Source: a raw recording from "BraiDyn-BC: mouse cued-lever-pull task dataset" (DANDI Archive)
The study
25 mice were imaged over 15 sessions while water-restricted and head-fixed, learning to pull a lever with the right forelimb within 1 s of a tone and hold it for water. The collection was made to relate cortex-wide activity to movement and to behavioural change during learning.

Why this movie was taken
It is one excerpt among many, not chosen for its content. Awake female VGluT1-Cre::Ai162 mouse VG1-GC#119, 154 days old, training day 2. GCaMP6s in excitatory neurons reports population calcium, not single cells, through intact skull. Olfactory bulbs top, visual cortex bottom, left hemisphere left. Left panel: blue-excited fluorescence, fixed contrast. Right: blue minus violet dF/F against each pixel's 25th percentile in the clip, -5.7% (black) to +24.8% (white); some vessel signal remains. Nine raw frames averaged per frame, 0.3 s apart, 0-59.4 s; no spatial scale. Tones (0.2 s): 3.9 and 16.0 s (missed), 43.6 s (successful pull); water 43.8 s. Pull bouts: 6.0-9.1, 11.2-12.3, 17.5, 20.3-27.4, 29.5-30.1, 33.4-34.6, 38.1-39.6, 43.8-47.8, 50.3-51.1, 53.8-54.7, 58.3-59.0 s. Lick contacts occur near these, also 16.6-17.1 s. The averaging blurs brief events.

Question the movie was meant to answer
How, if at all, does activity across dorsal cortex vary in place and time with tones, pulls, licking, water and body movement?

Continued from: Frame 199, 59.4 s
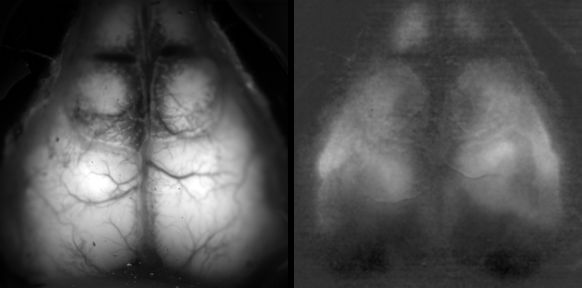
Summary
Excitatory neurons across the dorsal cortex of an awake mouse share thalamic, callosal and long-range connections, and GCaMP6s reports their pooled calcium. Frontolateral, face-mouth and limb areas switched together between quiet and active, usually on both sides, but for different lengths of time. Frontolateral and face-mouth cortex followed lick contacts: they were intense at 16.8-17.1 s, when the mouse licked with little limb activity, lapsed in the long pull at 20.3-27.4 s once licking stopped at 20.7 s, and stayed active in the rewarded pull at 43.8-47.8 s, when licking lasted until 47.4 s. Limb areas followed pulling and body movement, staying near 11-12% through most of the long pull, probably through touch and posture feedback.

After later pulls the front quieted first and limb cortex faded last (35.4, 41.1, 52.5 and 55.5 s), often followed by a trough below reference that reduced firing and blood inflow may share. Visual cortex and the bulbs kept different schedules. At 59.4 s limb and face-mouth areas were active while visual cortex was low.

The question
Partly. Activity varied clearly with movement. A fit of lick and pull times gave frontolateral and face-mouth areas about 11-13% per unit of licking but only 1-3% for pulling, and limb areas about 10-11% for pulling but 3-4% for licking; it explained a quarter to three-fifths of their variance. Limb activity also followed the load sensor's two-second body-movement means (correlation 0.8). In a rest recording of this mouse a day earlier, eight seconds of repeated pulling without lick contacts raised limb areas strongly and frontolateral cortex only 2-5%, although one short lick-free pull did raise it; a second mouse did not show the split clearly. Activity also arose without a recorded pull, tone or lick (9.3-10.8 s during strong body movement; medial posterior cortex at 37.5 s with almost none). The missed tones gave no consistent response: none was clear after 3.9 s, and the rise after 16.0 s ran into licking. Tone, pull and water fell within 0.2 s at 43.6-43.8 s, so their effects cannot be separated. Right-forelimb pulls produced no consistent left bias in limb cortex. Because licks and pulls overlap, and 0.3 s averaging hides fine order, causes remain uncertain. Vein flashes at pull onset did not follow the small sideways brain shift, so they more likely show residual blood signal. One early session cannot show learning.

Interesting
1. Right limb cortex and a posterolateral band, perhaps trunk or parietal cortex, outlasted frontal activity after several pulls (35.4, 41.1, 52.2, 55.5 s), but the right bias was absent after the rewarded pull (48.9 s). Left-limb bracing or posture could drive it. I am fairly confident of the pattern, but unsure of the cause. Filming all limbs, measuring left-paw force and mapping responses to left-paw touch would test this.

2. The bulbs were usually already low before a pull or lick began and recovered within about a second after licking stopped (17.7, 48.3, 55.2 s). They dropped at lick onset itself only around 11.3 and 16.8 s, and at 10.5 s the right bulb fell alone. Their two-second means followed body movement (correlation about 0.7), so movement-linked sniffing, with pauses during licking, is a plausible drive. Confidence is moderate, since breathing was not measured and blood signal may contribute. Nasal airflow recording from each nostril and a calcium-insensitive fluorophore would separate these.

3. Right visual cortex brightened alone before two self-initiated pulls (49.8, 53.7 s) but not before the last; at 37.5-37.8 s it rose weakly with a stronger medial posterior rise before another. It could reflect one-sided visual input or a local drive unrelated to pulling. Confidence is low. Many pulls, eye tracking and trials in darkness would show whether it predicts action.

